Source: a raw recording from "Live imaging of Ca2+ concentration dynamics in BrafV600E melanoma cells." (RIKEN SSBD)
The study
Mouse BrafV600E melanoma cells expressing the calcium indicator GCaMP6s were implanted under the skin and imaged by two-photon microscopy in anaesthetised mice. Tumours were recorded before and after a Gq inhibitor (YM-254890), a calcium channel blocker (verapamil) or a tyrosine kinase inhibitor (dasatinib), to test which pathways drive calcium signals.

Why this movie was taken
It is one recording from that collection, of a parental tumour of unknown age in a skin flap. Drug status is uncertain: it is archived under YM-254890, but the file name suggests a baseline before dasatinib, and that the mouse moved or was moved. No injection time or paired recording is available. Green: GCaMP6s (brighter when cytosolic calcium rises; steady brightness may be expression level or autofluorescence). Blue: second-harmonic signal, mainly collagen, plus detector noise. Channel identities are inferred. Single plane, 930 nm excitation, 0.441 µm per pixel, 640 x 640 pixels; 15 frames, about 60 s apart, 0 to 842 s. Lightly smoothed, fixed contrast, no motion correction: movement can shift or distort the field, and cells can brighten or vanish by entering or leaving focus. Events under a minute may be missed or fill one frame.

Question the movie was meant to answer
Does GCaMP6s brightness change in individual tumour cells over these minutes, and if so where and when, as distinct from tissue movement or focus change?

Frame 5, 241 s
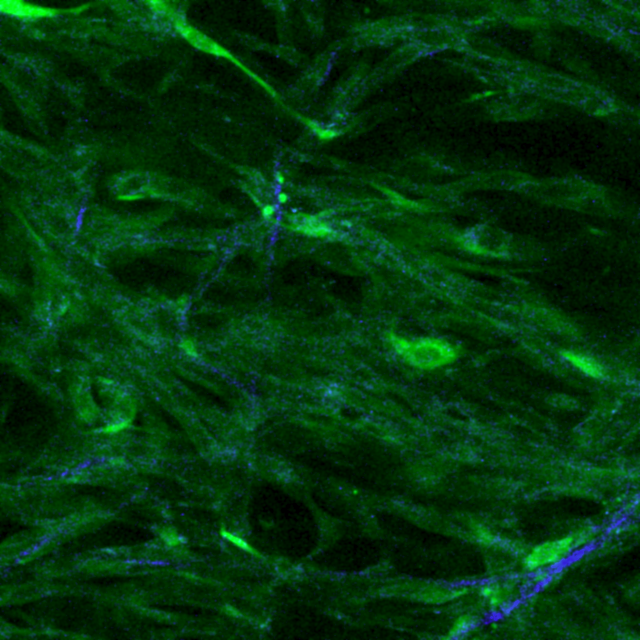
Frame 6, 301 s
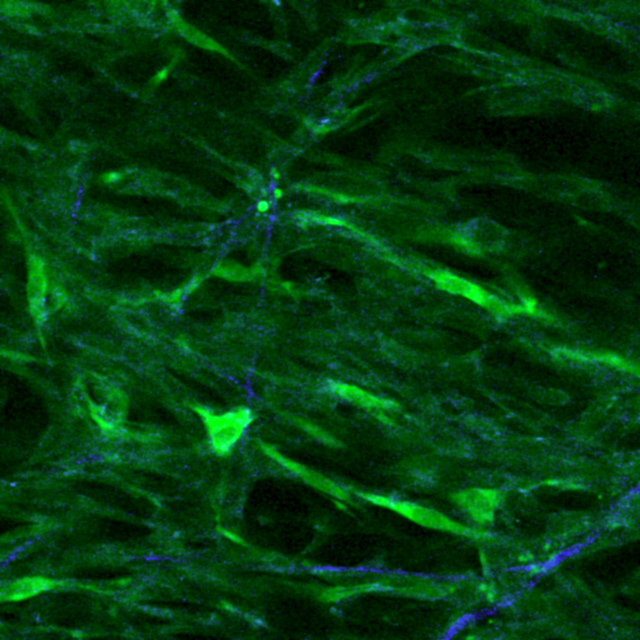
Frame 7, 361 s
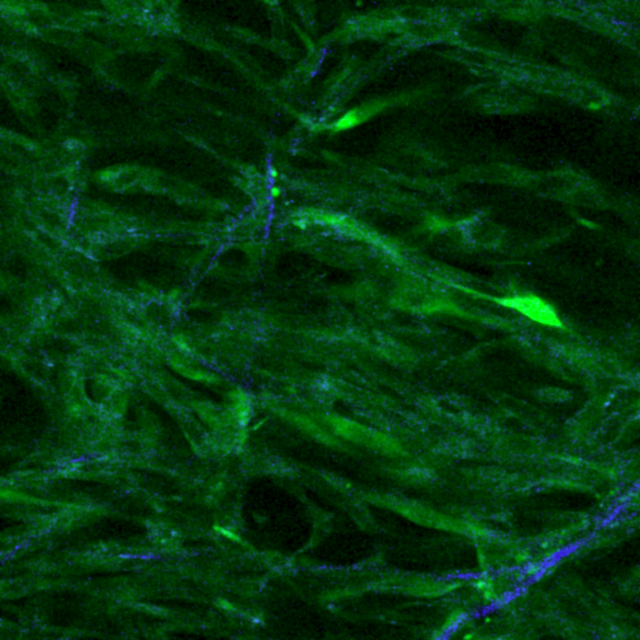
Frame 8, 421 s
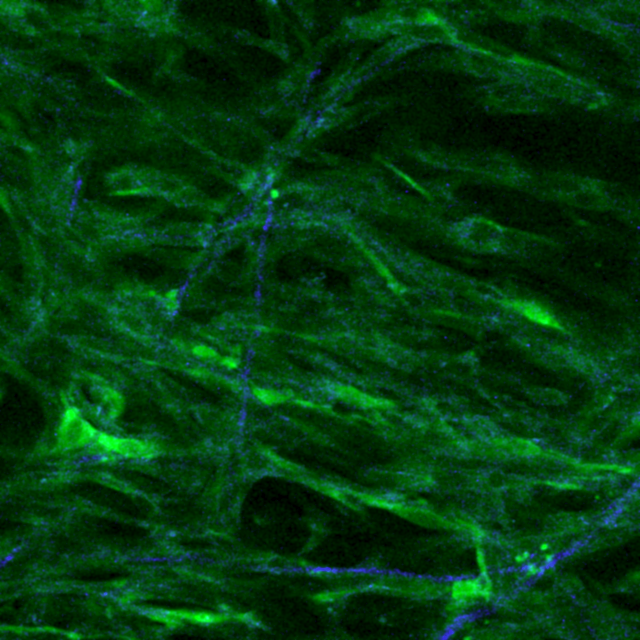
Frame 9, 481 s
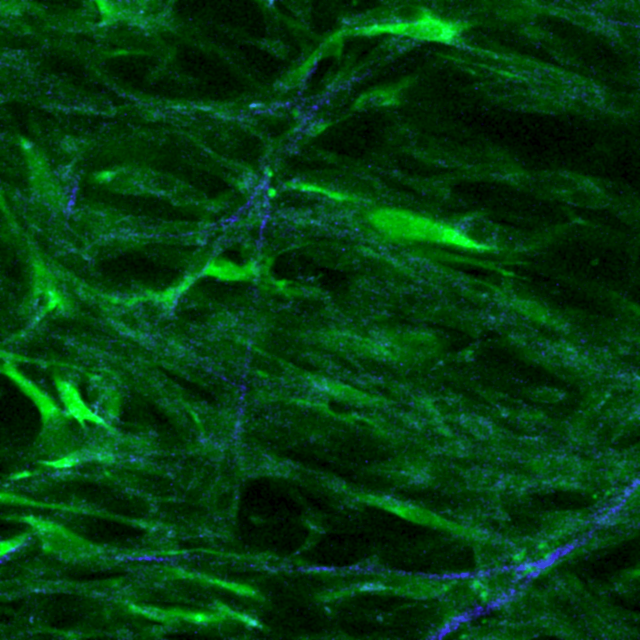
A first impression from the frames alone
A possible outward sequence repeats along the stream pair. At 241 s a patch glows beside the junction; at 301 s the inner cell and its process are bright and the outer cell is lit; at 361 s the outer cell dominates while the inner soma is lost and part of its process still glows; at 421 s the outer cell dims. A similar order recurs: patch at 601 s, both cells at 662 s, outer cell at 722 s, dimmer by 782 s. The outer cell was not bright at 180, 241 or 541 s in planes resembling 361 and 722 s, so depth family alone does not explain its peaks. The distance is of order 100 µm, so any spread would be near 1 µm/s or the cells may simply decay at different rates. In other tissues gap junctions or released ATP relay calcium between cells. The notes report co-firing and find no visible order. The patch may be another cell, and depth changes accompany each step.

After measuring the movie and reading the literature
Outer tumour cell peaks after its neighbour, twice
In a living mouse melanoma, an outer tumour cell was brightest with calcium one frame (a minute) after its inner neighbour lit up, in two of the inner cell's three possible events, but the glow said to start the sequence is not one repeating event and nothing here shows a signal passing between the cells.

What cannot be shown comes first. One plane a minute does not resolve onsets, no second movie exists, and no coupling or ATP block was available. A signal passing between these cells is untested.

The reader described a glow by the collagen junction, then an inner cell, then a tapered outer cell, twice. The last step holds as an order of peaks. The inner soma brightens about five-fold at 301 s and 662 s; the outer body is highest at 361 s and 722 s and remains raised a minute later. Counting every candidate, 2 of 3 inner brightenings are followed by an outer peak. The exception, at 541 s, may be another cell, and the next frame is out of plane. Of three outer episodes, two follow a bright inner cell; the one at 0 s has no visible antecedent.

The outer trace follows the inner best at one frame (r 0.71, permutation p 0.010, circular-shift p 0.07), not in the same frame (r -0.01). This pair was chosen after looking. Across the field, neighbouring active spots do not show repeated one-frame order more often than shuffled ones (10 of 88, p 0.28). Coincidence is therefore a serious rival.

Does the outer cell start with the inner? At 662 s its body is plainly lit; at 301 s it is only 1.6 SD above its quiet level, though the knob between the cells is bright. That favours a delay in the first cycle. Yet the knob also lights at 120 s with the inner dark, and its owner is unknown.

Focus is not the whole story. Between frames 6 and 8, with broadly similar texture, the inner falls seven-fold while the outer rises 2.7-fold. Texture around the inner cell matches no worse at 361 and 722 s than at 421 s. Around the outer cell it matches less well, and its peaks are clipped, so peak size is insecure.

The first step fails. The 241 s glow is compact and bright; the 601 s glow is dim, rounded, about 4 um away and in another plane. The 241 s site glows equally at 0 s with no inner event after it. The kymograph shows no travelling front.

Astrocyte waves run 9-23 um/s, crossing this 38 um pair in seconds. The nearest paper opened mentions frequent transients in melanoma tissue and reports PGE2-driven PKA spread elsewhere, not in melanoma. What remains new is one pair with a repeated peak order. Overlapping transients with different kinetics is my leading account, at about 45%; coincidence is 30% and a relay 20%.

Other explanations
(a) Independent cells that coincide twice. For: two events, a pair picked after looking; near pairs in the field show no excess of such order (10 of 88, p 0.28). Against: same order and a six-minute spacing both times; r 0.71. 30%.

(b) Directed relay, inner to outer, across the contact. For: peak order in 2 of 2 paired events; knob lit before the body at 301 s; lag-one correlation. Against: 541 s not followed (cell identity and plane uncertain); knob lit at 120 s without the inner; both bodies lit at 662 s; no field-wide excess; known astrocyte waves at 9-23 um/s would cross 38 um in 2-4 s. 20%.

(c) Outward wave from the junction through patch, inner, outer. Against: patches differ in shape, place and plane; the 0 s patch is followed by no inner event; process and inner soma light in the same frame. 3%.

(d) Focus or motion alone. For: the outer ring matches less well at its peaks (0.57, 0.51). Against: opposite changes between frames 6 and 8. 2%.

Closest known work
Nearest: PMC10945702 (opened by passages). Same: frequent calcium transients in melanoma tissue mentioned; a calcium-firing cell affecting neighbours. Different: the spread is PKA activation by PGE2 in MDCK cells and epidermis, and it was not seen in melanoma. Left as new: only the repeated peak order in one melanoma pair, in one movie.

PMC12450637 (opened by passages). Same: slow calcium oscillations in melanoma cells at about 0.2 per min. Different: cultured GNAQ/11-driven uveal melanoma; neighbour order not in the passages read.

PMC5640625 (opened by passages). Same: calcium waves between neighbouring cells by gap junction and ATP. Different: cultured astrocytes, evoked, 9-23 um/s.

PMC10847113 (opened by passages). Same: tumour-cell calcium activity related to connectivity. Different: glioblastoma networks.

PMC11496778 (opened, no match to melanoma).

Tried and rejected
- My first reading, that the pair fires together in both cycles: narrowed, because the outer body at 301 s is only 1.6 SD above quiet.
- My first claim that focus exaggerates the inner loss in frames 7 and 13: withdrawn, because the inner ring matches as well there as in frame 8.
- Junction-to-outer kymograph: no steady slope.
- Six-minute rhythm: lag-6 p 0.0004 over the whole field (max-lag p 0.016), but p 0.12 without the stream.
- Field survey: no significant excess of ordered near pairs (10 of 88, p 0.28).
- Frame 11 registration unreliable (0.29-0.49); frame 15 is a different view and was not used for the sequence.
- Speeds (0.64 and 1.8 um/s per 60 s step) have no meaning without resolved onsets.
- Data handling: this is one plane, not a projection. Missing time between frames and cells cut by the plane could create or hide an order; smoothing (1 px) cannot; contrast clipping hides the true outer peak.

